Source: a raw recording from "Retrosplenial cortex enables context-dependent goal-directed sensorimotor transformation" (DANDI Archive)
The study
Thirsty head-fixed mice lick for water after a brief single-whisker deflection, rewarded in only one of two background noises (alternating every 20 trials); licking after a tone is always rewarded. The authors ask how context changes the flow of cortical activity from sensation to movement.

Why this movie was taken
It is one of many sessions, here a calcium-insensitive control. Awake mouse PB197; marker tdTomato (inferred; the file says jRGECO1a), so changes reflect blood, movement or stray light, not calcium. One panel: widefield dF/F of left dorsal cortex through the skull; single cells not resolved. Anterior right, lateral up, midline along the bottom; the top right corner is outside the brain. Approximate atlas positions (x from left, y from top, %): whisker S1 (36,42), auditory (26,18), tongue/jaw M1 (74,52), whisker M1/M2 (70,81), retrosplenial (43,90). Excerpt 0-29.85 s, 200 frames, 15 raw frames averaged each (about 0.15 s); pixels 27.8 µm, enlarged 2x. Each pixel's 25th percentile is subtracted; black -2.2%, white +5.0%; no haemodynamic, motion or bleaching correction. Brown noise (whisker not rewarded). Events: 2.9 s whisker deflection, no lick; 12.3 s tone, no lick; 21.8 s tone, first lick ~22.5 s, water. Other movements are not listed.

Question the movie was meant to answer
Without a calcium indicator, does the signal change around stimuli or licking, and if so where and when?

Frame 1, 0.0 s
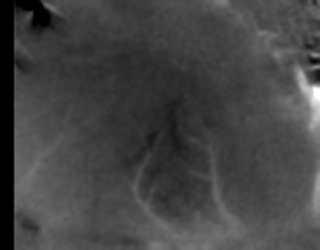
The left dorsal cortex of an awake, thirsty mouse is seen here through the skull: sensory areas such as whisker S1 and auditory cortex, and frontal motor areas that help turn sensation into licking, all fed by pial arteries and drained by veins, many running toward the midline. Active neurons normally make nearby arterioles dilate, so blood volume rises over about a second; movement and arousal also alter blood flow across the cortex. Because tdTomato does not sense calcium, spiking cannot brighten it directly. Haemoglobin absorbs its excitation light and some of its emission, so more blood should dim the tissue. The session therefore asks how much whisker, tone and lick signals could come from blood or movement alone.

No listed event has occurred yet, but the cortex is not uniform. Central sensorimotor tissue is below its own low baseline, probably holding more blood than usual, while posterior and medial cortex is nearer or slightly above it. Two branching vessels, probably veins draining toward the midline, stand out above the parenchyma, which suggests less absorption along them now, though slight displacement could contribute. The intense, paired light and dark signals at the anterior edge more likely reflect movement or stray light than cortical physiology.

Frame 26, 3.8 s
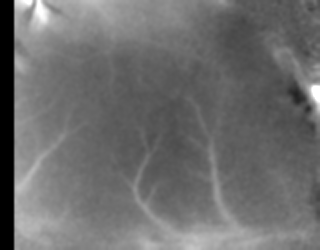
The cortex goes through a large, fast swing in blood content that does not depend on the whisker, with a brief movement of the animal inside it. By 0.6 s the parenchyma, the branching veins and the midline, where the sagittal sinus runs, have brightened. From 1.1 to 1.9 s fur beyond the cortex moves and tiny surface marks gain paired light and dark edges, so the brain shifts slightly; a hemisphere-wide jump of about 1.7% at 1.35 s lasts one 0.15 s frame, too brief for blood. The tissue then falls by about 3% to its lowest at 2.7 s. By then the veins have already reversed to darker than tissue, so they probably engorge before the deflection at 2.9 s. By 3.8 s tissue and vessels have rebrightened.

Distant veins reversing together suggests a shared drive, such as altered venous pressure. The anterior sinus is darkest only at 3.0 s, after its tributaries, which fits blood moving downstream better than a focus shift striking all vessels at once. Whisker S1 shows no separate focal response, but a small one could be hidden. The central patch that stays darkest to 3.2 s was also dark at 0 s. The anterior edge reverses sign without following the veins consistently, favouring movement or stray light there.

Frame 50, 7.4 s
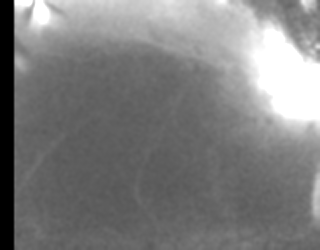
The cortex finishes a second spontaneous-looking blood swing and then goes quiet. At 4.2-4.3 s the parenchyma and branching veins are brightest, so probably hold least blood, while a thin dark line crosses central cortex from the lateral side and persists at 5.0 s as the tissue dims. This is probably a middle cerebral artery branch dilating. The veins fade most by 5.6 s, and the anterior sinus, still bright at 5.1 s, fades after them. An artery-tissue-vein-sinus order fits an inflow of blood and is harder to explain by a focus shift alone. The artery's line is no longer distinct by 5.6 s, as if its diameter has returned toward baseline.

This refilling begins about 1.5 s after the deflection, but it spans the hemisphere and resembles the swing before the stimulus, so a whisker-evoked cause is unproven. From 5.6 s most cortex stays within about half a percent of one level. At 6.3-6.5 s the anterolateral rim darkens briefly and fur beyond it moves, yet tissue and veins brighten only slightly, so a visible movement need not shift much blood. The rim then saturates by 7.4 s without a listed event or a matching vascular change, probably stray light from the face or a forelimb.

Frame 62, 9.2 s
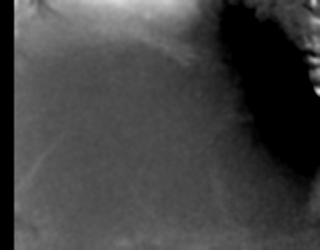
The cortex takes up slightly more blood, then the mouse moves. From 8.2 to 8.9 s the parenchyma and midline dim by roughly 0.7% and the faint veins nearly disappear, a milder version of the earlier refilling. No listed event accompanies it and the fur beyond the cortex is still, so slow vasomotion or a change in arousal is the likely driver, although with no artery seen leading it the case for inflow is weaker this time.

At 9.0 s the fur moves and the whole hemisphere dips by a further 0.8% for a single 0.15 s frame, while tiny surface marks gain paired light and dark edges. Blood could hardly leave again so fast, so this dip is more likely a slight brain displacement or a change in light. The anterolateral rim, saturated since 7.4 s, falls below the dark limit by 9.2 s, and the bright spot at the posterolateral edge vanishes. A held posture ending, which changed the stray light, fits two distant edges switching together. Central veins reappear in place, so the displacement was small. The dark flank reaches tongue/jaw M1, which falls by about 1.6%, so an unlisted movement could mimic a lick-related motor signal.

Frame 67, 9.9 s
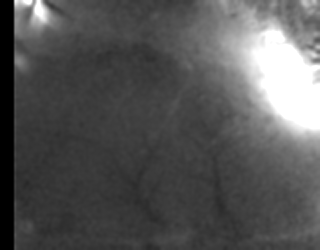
The cortical veins appear to empty and then overfill within about 0.6 s, probably because a movement changed venous pressure. At 9.3 s three branching veins, the midline and posterior-medial tissue brighten together, then fade by 9.6 s. By 9.9 s the two central veins have reversed to darker than the surrounding tissue, so probably hold more blood. Dilation driven by local neurons usually takes longer than this and would not engage distant veins at once. In mice, abdominal muscle contraction can also press on and shift the brain, so a change of focus could contribute.

A thin line in central-lateral cortex, perhaps the earlier artery branch, is faintly bright while the veins are dark, which does not look like arterial inflow driving the filling.

The anterolateral rim flips from dark to saturated between 9.6 and 9.9 s, so a brief movement fits better than the lasting change of posture I suggested. Its glare reaches toward tongue/jaw M1 with no listed lick or stimulus.

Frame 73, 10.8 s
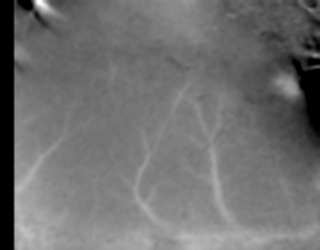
The cortex now empties the blood it took up around 9.9 s. The central veins stay darker than tissue at 10.1 s, blend into it by 10.4 s, then brighten through 10.8 s along with a posterior vein and the midline over the sagittal sinus. Parenchyma brightens by roughly 2%, most posteriorly and medially. Distant veins reversing together within about 0.7 s suggests a fall in venous pressure or squeezing of the veins, though slight displacement could contribute, since fine surface marks begin to show paired edges at 10.8 s.

The anterolateral rim stays saturated until 10.5 s, then collapses by 10.8 s as the posterolateral spot reverses and the fur moves. The veins change first, and tissue brightens as the glare shrinks, so glare cannot explain the rise. Probably both belong to one movement, which is not listed.

The thin central-lateral line meets a central vein and looks continuous with it once both are bright, but it holds the same slight brightness throughout while the vein swings from dark to bright. That independence favours an artery branch crossing the vein over a tributary draining into it.

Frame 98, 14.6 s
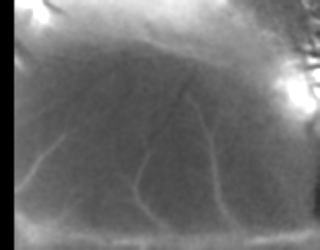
The cortex goes through its largest and fastest blood swing so far. Tissue jumps by over 1% within one 0.15 s step at 10.95 s, as the fur moves and surface marks show slight displacement, then peaks at 11.4 s with bright veins, so it probably holds least blood. The veins fade by 12.0 s and are already darker than tissue at 12.15 s, just before the tone. At 12.6 s, about 0.3 s after it, tissue has fallen by at least 5.5%, central cortex is below the dark limit, and posterior vessels are darker still, suggesting engorgement. By 13.3 s the veins are bright again. The anterior sinus is darkest later, at 13.05 s, and clears later.

A local response to sound would favour auditory cortex and build more slowly. This fall spans the hemisphere and was under way beforehand, as an unlisted movement subsided, so a venous pressure change linked to that movement is likelier, perhaps reinforced by a startle. Brain displacement could add to it. Tongue/jaw M1 darkens too, without a listed lick, while the rim brightens, so uniformly failing illumination is unlikely.

The central-lateral line is brightest at 12.0-12.2 s as veins turn dark, then dark at 14.6 s beside bright veins. That opposition supports the artery reading: narrowed first, then dilating about two seconds later.

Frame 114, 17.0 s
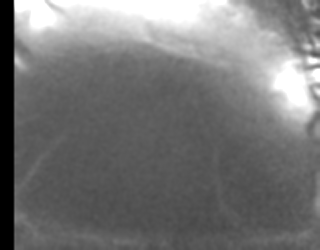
The cortex settles after the large swing around the tone as its veins refill. By 15.0 s the two central veins have lost most of their brightness, and by 15.3 s they nearly match the parenchyma, while the posterior vein stays visible. The parenchyma barely dims, so this is mainly blood returning to veins, perhaps unevenly.

The dark central-lateral line mostly disappears along with the bright veins, leaving a faint lateral stretch at 15.3 s. A dilated artery narrowing as veins fill would fit, but both fading within about 0.4 s also fits a pressure or focus change, so the artery-vein order stays unproven here.

The parenchyma then rises by under 1% to 16.2 s and falls by 17.0 s, with the central veins faintly returning and fading. The midline sinus gains only about a third as much, so it loses contrast, which argues against a uniform illumination change. The lateral margin follows the same cycle as the tissue, so some shared stray light cannot be excluded. With no listed event and almost no fur movement, slow vasomotion is the likelier driver.

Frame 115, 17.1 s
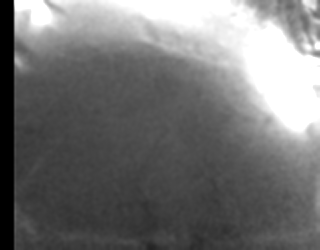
The cortex takes up a little more blood, mainly in its veins, probably as the mouse starts another unlisted movement. Within a single 0.15 s step the posterior vein nearly vanishes, the anterior central vein changes from slightly brighter than the parenchyma to slightly darker along part of its course, and the midline over the sagittal sinus loses brightness. Central and medial tissue dims by roughly half a percent. That is too fast and widespread for neurally driven arteriole dilation, so a rise in venous pressure fits better, though a small focus shift could contribute.

The anterolateral rim flares into saturation at the same moment, repeating the pairing with venous darkening at 9.9 s. This strengthens the idea that both come from one movement, probably of face or forelimb with trunk effort. Added glare cannot darken veins, but it reaches the lateral side of tongue/jaw M1, so a rise there would not show cortical activity.

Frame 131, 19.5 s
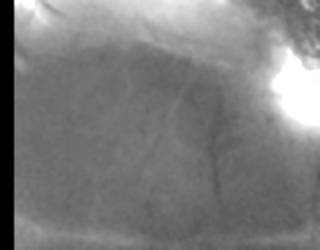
The cortex empties its veins and then steadily refills them after an unlisted movement. At 17.6 s the medial stretches of both central veins are darker than the parenchyma, suggesting engorgement. By 17.9 s they have reversed, and through 18.3-18.8 s the veins, small tributaries and midline sinus stand out brightly while the parenchyma has risen by roughly 3%. Less blood in both fits this. The anterolateral glare shrinks as tissue begins to brighten, so its spread cannot explain the rise.

The return is gradual, running from about 18.8 s to the end of this interval, and uneven. By 19.5 s the posterior vein has vanished and the anterior central vein is darker than tissue, with its neighbour just turning. The line still bright lateral to that neighbour is the presumed artery branch, not the vein: it stays almost unchanged while the veins darken, so it probably remains narrowed. With the artery not dilating and the fur nearly still, arterial inflow does not look like the cause of this refill; slowed venous outflow fits better, though tilt or focus change could contribute. The darker anterolateral tissue may hold more blood or simply be losing glare. Swings this large, without a stimulus or listed lick, could easily mask or mimic an evoked response.

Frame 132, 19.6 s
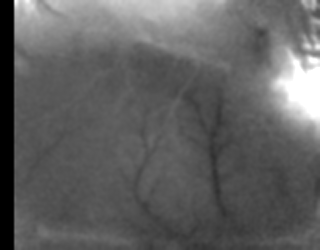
The cortex's drainage continues to fill with blood across several territories. Both central veins and their side branches are now darker than the parenchyma, the posterior vein shows as a faint dark line, and the anterior midline sinus fades. Tissue dims by roughly 0.7%. The anterior central vein has been losing brightness at a steady rate for about a second, so this 0.15 s step is one part of a gradual filling, and the unevenness at 19.5 s was largely a brief lag between territories. A rise this slow is no longer too fast for vessel tone to play a part, although raised venous pressure remains possible, and refocusing could sharpen the vessels.

The central-lateral line stays bright where it meets the dark vein, while a separate branch of that vein darkens. A fainter bright line runs from the posterolateral side. These are probably middle cerebral artery branches still holding less blood, so arteriole dilation is unlikely to be driving the filling.

The anterolateral glare shrinks this time, so its earlier pairing with venous filling is not fixed. Losing glare may dim nearby motor cortex, but cannot draw fine dark veins.

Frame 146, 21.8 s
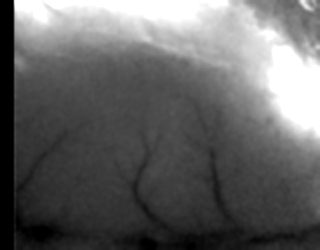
The cortex's drainage is now engorged and stays so for about two seconds, longer than the roughly one-second engorgement around the first tone. The central veins, already dark, are joined by the posterior vein and the midline sinus, which turns from partly bright to among the darkest structures by 20.4 s. This filling from surface veins to sinus fits blood draining downstream; back-pressure alone should reach the sinus at least as early, so my pressure explanation is weaker here, though a held effort could still sustain the engorgement. Fur beyond the cortex is almost still from 20.1 s, so a held posture or quiet rest fits better than continued movement.

The bright central-lateral line fades by 21.0 s, while the parenchyma, after a slight rise near 20.4-20.7 s, dims to 21.8 s. The presumed artery may be relaxing back from constriction as tissue refills.

The lateral and anterior margins saturate while medial tissue darkens, probably stray light from the brief unlisted movement at 19.6-20.0 s, and it reaches the edges of auditory cortex and tongue/jaw M1. The tone therefore arrives on a shifted vascular baseline, and these changes cannot be tone- or lick-evoked.

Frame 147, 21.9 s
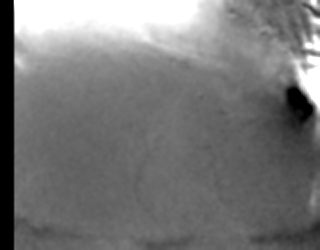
The cortex abruptly empties its engorged veins just as the tone sounds. Within one 0.15 s step both central veins and the posterior vein almost vanish into the parenchyma, which brightens by about 1.2%. The midline sinus also brightens but keeps dark stretches, so it clears later than the surface veins. The fur beyond the cortex, still for more than a second, starts moving in this same step, so the emptying more likely accompanies the onset of a movement than the end of one. A fast early blood loss from midline draining veins at movement onset is known in other head-fixed mice (PMC11931294), although refocusing could contribute here.

Neurally driven dilation is too slow for this and would dim the tissue. Auditory cortex shows no separate focus beside the lateral glare. A quick startle or orienting movement to the tone is possible, but coincidence with another unlisted movement cannot be excluded.

The anterolateral rim collapses from saturated to below the dark limit as hair-like streaks, probably fur or whiskers, appear beyond it. Tongue/jaw M1 misses most of the hemispheric rise, probably because it loses glare, well before the first lick.

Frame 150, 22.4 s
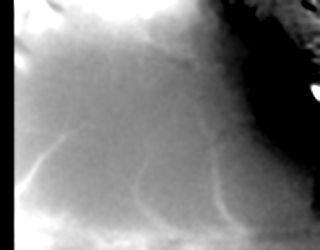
The cortex keeps losing venous blood after the tone, just before the first lick, while the mouse is moving. The posterior vein is bright by 22.1 s. The anterior central vein brightens first near the midline, then farther laterally by 22.4 s, with its neighbour following. The anterior sinus, farther downstream, stays darker than tissue until about 22.2 s, so this is not a simple clearing from the outlet upstream. Surface marks around the vein's fork show paired edges at 22.1-22.2 s, so a slight brain shift may hide its lateral part for a moment. The posterior midline saturates. Parenchyma rises by about 1.3%, mostly by 22.1 s, with no focus in auditory cortex; arteriole dilation would dim it.

The anterolateral rim and adjoining frontal margin fall below the dark limit within one step, and the darkness then holds almost steady. That suggests a face or forelimb posture, perhaps preparing to lick, blocking stray light, rather than blood. Tongue/jaw M1 loses about 0.9% in that step, so movement before spout contact could create a false "motor" decrease beside a false rise elsewhere, without any calcium signal.

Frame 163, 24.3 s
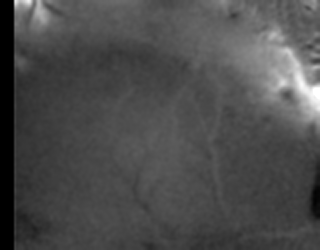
The cortex stays low in venous blood as the mouse starts licking for water, then refills abruptly. From 22.6 to 24.0 s the posterior and both central veins stay bright, and their small tributaries emerge by 23.4 s. Posterior-medial tissue saturates most widely at 23.4-23.7 s. The emptying began before the first lick, so licking may prolong it but did not start it. Movement-linked pressure on the veins remains likely; arousal-driven constriction could add to it, although the presumed artery branch shows no clear narrowing before about 24 s.

The frontal shadow nearly lifts at 22.8 s, about 0.3 s after the first lick, and tongue/jaw M1 rises by about 0.6% for that one frame, while veins and tissue hold steady. It then returns and spreads toward tongue/jaw M1 by 23.6 s, so the drinking posture is interrupted rather than fixed; single licks, typically 6-8 per second in mice, would blur at this averaging.

Between 24.0 and 24.3 s parenchyma falls by about 2.5%, the posterior vein vanishes and one central vein turns dark, while the rim brightens and the fur moves. That is too fast for neurally driven dilation, so a posture change affecting venous outflow is likelier, with refocusing or altered stray light possible. Without any calcium sensor, drinking thus accompanies a broad "activation", a false frontal "suppression", and a sudden reversal.

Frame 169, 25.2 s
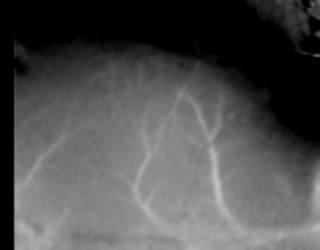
The cortex briefly finishes filling its veins, then empties them within about half a second. By 24.4 s the posterior vein joins one central vein as darker than tissue, and the midline sinus is darkest at 24.6 s. The anterior central vein, which never turned clearly dark, brightens first, at 24.8 s, then the others and their tributaries by 24.9 s; the anterior sinus clears mostly by 25.2 s, behind the surface veins as at 21.9 s. Parenchyma rises by about 2%. The filling I attributed to a posture change lasted only about 0.5 s, so a brief movement-linked pressure pulse fits better, with refocusing possible.

The central-lateral line stays mildly bright in both states and brightens only slowly while the veins reverse. It keeps its own time course, as expected of an artery branch whose tone changes over seconds.

The rim turns from glare to a smooth shadow that darkens the lateral margin by 25.1 s and stretches to the frontal margin at 25.2 s, probably a raised forelimb or moved face blocking light. It takes auditory cortex down by about 1.2% from 24.8 s and leaves tongue/jaw M1 almost flat as the rest of cortex brightens: false auditory suppression beside false activation, seconds after reward.

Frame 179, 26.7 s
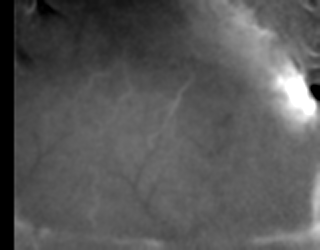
The cortex stays low in venous blood for about another second, then refills its surface veins within roughly 0.4 s. The veins peak near 25.6 s, and parenchyma stays bright to 26.3 s. By 26.7 s the tissue has fallen by over 2%, and the posterior and one central vein are darker than it, while the other nearly disappears. This is again too fast for neurally driven dilation, so a movement-linked change in venous pressure is likelier, with refocusing possible.

Stretches of midline sinus stay bright as its tributaries darken. Filling upstream first favours drainage over simple back-pressure from the sinus, and a focus shift should have changed both together.

The central-lateral line is at its brightest at 26.4-26.6 s, and it and fine posterolateral branches stay bright as veins reverse, so they are probably arteries still narrowed. The tissue is therefore refilling without arterial dilation on the surface.

The lateral-frontal shadow lifts by 25.5 s with little venous change, giving tongue/jaw M1 a false rise of about 1%; glare returns only as veins fill. Shadow and venous state are therefore separable.

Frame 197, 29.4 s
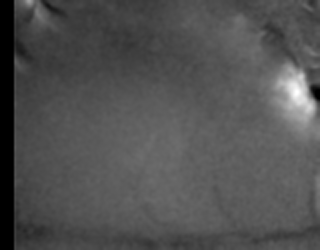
The cortex engorges strongly, empties, then goes through a weaker refill and settles, about 5-7 s after reward. By 27.2 s all three main veins and many tributaries are dark, and the sinus has followed, with lateral cortex, including auditory cortex, near or below the dark limit. By 27.6 s the tissue has rebounded and the surface veins have largely cleared, but the sinus, darkest at 27.3 s, stays dark. Filling and clearing late each time, the sinus behaves as a vessel downstream of the veins. The fur is nearly still from 27.0 s, so the rebound has no visible movement to drive it; a passive recovery or an unseen trunk effort remains possible, and a focus shift alone would not delay the sinus.

Both central veins are bright at 28.1 s, faintly dark again at 28.9 s and nearly gone by 29.4 s, while the posterior vein never brightens, so territories differ.

The bright central-lateral line is still faintly visible as the veins engorge at 27.0 s and fades by 27.2 s, but it does not return when the veins clear. The presumed artery is probably relaxing from its narrowed state on its own, slower course.

The anterolateral glare is almost unchanged from 27.2 to 27.6 s while veins reverse, so stray light did not drive that swing. Without any listed event or calcium sensor, auditory cortex shows a false "suppression" and rebound.

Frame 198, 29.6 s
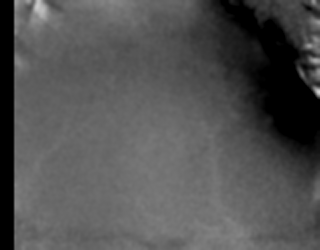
The cortex loses a little blood, mainly from its venous drainage, as the mouse probably makes another unlisted movement, so the settling I described at 29.4 s was only a pause. Within one 0.15 s step the anterior central vein goes from faintly dark to faintly bright, a faint posterior line, perhaps the posterior vein, appears bright, and the midline sinus loses much of its darkness, most clearly anteriorly. Parenchyma brightens by roughly half a percent, including auditory cortex. This is too fast for neurally driven vessel changes, so a fall in venous pressure is likelier, with refocusing possible.

The anterolateral rim collapses from glare to below the dark limit, probably because a forelimb or the face blocks stray light. The shadow's edge reaches tongue/jaw M1, which misses most of the rise.

This repeats the pairing seen at 21.9 s, now without a tone or listed lick. That earlier change therefore need not have been sound-evoked, and a calcium-free signal can again mimic activation beside frontal suppression.

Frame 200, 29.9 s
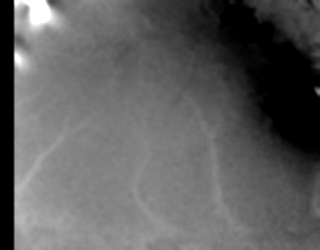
The cortex finishes emptying its veins, then begins to steady. Almost all of the change falls within one 0.15 s step: by 29.7 s the posterior and both central veins stand out brightly, most of the midline sinus clears, and parenchyma rises about 1%, most in posterior-medial cortex. By 29.9 s tissue has slipped back slightly while the veins stay bright. Such speed again favours falling venous pressure over neurally driven constriction, with refocusing possible. The posterior vein is now the brightest, so the territorial difference I drew at 29.4 s was not lasting.

The frontal shadow widens at 29.7 s, then partly retreats as tissue dims slightly, while a softer shade spreads along the lateral margin. A moving forelimb or face fits, and the retreat cannot explain the tissue dimming.

This movie thus shows percent-scale, hemisphere-wide signals without a calcium sensor. They occur near the tone and licking but equally without listed events, so movement-linked blood and light changes could mimic posterior activation beside frontal suppression.

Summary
In this tdTomato cortex spiking cannot change the fluorophore. Blood can, because haemoglobin absorbs light, so veins and tissue probably dim as they fill and brighten as they empty. Pial veins draining to the midline sinus repeatedly reversed together, over about 0.3 to 1.3 s, while parenchyma moved by 0.5-3%, and by at least 5.5% around the first tone. Veins engorged before the whisker deflection (2.5-3.0 s), cycled without any listed event (9.3-10.8, 17.1-19.6 s), and turned dark just before the first tone (12.15 s). They stayed engorged for about 2 s before the second tone, cleared at 21.9 s as the fur began to move, stayed low during early licking, refilled by 24.3-24.6 s, and cycled again to 29.9 s. The anterior sinus followed its veins by about 0.3 s, and an artery-like tree kept its own slower course; a focus shift alone explains neither. Brief displacement is nevertheless visible at 1.1-1.8, 9.0-9.3, 10.8-11.7 and 22.1 s, and some single-frame jumps (1.35, 9.0 s) are too short for blood. Separately, glare and shadow at the anterolateral rim probably came from face or forelimb movement and spread toward motor and auditory cortex.

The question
Yes, but the movie answers only partly. Around the second tone and licking (21.9-24.0 s) the signal rises across the hemisphere, by up to about 5% posterior-medially, while tongue/jaw M1 is flat or falls. The same pair, a posterior-medial rise with a tongue/jaw M1 fall, appears after the stimulus in three of five lick trials in two other control mice, so it is probably not peculiar to this trial. The largest fall spans the first tone (12.0-12.6 s) but began before it. No focal response appears in whisker S1 after 2.9 s or in auditory cortex. Swings of 2-3% also occur without listed events (9.3-10.8, 17.6-19.6, 27.2-28.9 s). With one deflection, two tones and one licking bout, neither coupling nor a small hidden response can be judged; even in one calcium session of the same task, the whisker S1 rise after single deflections did not clearly exceed spontaneous fluctuation. Averaging many aligned trials, with video, would settle it. The tdTomato identity is also inferred.

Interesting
1. The anterior sinus fills and clears about 0.3 s after its surface veins throughout the movie (correlation 0.91), with the same lag, more weakly, in another session of this mouse. Blood passing downstream is the likeliest reason. High confidence in the lag, moderate in the cause. Emptying at 21.9 s resembles the early loss of blood from draining veins at movement onset in other head-fixed mice (PMC11931294). Test with abdominal EMG, a second reflectance wavelength and two-photon tracking of brain position.

2. The central-lateral line belongs to a separate tree entering from the lateral side and is uncorrelated with the veins it crosses (about 0). It is bright at 12.0, 19.6 and 26.5 s and dark at 4.3 and 14.6 s, so it is probably a middle cerebral artery branch that narrows and relaxes over seconds. Its brightness follows fur movement by about 0.6 s (correlation 0.56), as if it narrows during movement. High confidence that it is not a tributary, moderate that it is an artery, low in the movement link. Test by imaging flow direction and vessel diameter.

3. Fur movement predicts no fixed direction of venous change: veins empty as it begins at 21.9 and 29.6 s, but fill at 9.9 and 24.3 s, and the rebound at 27.3-27.6 s comes with the fur nearly still. Frontal shadow likewise pairs with emptying at 10.8, 21.9 and 29.6 s but separates at 25.5 s. Different actions may press on the veins differently, or trunk effort may go unseen. Moderate confidence in a moving occluder, low in coupling. Test with synchronised body video and a light shield.

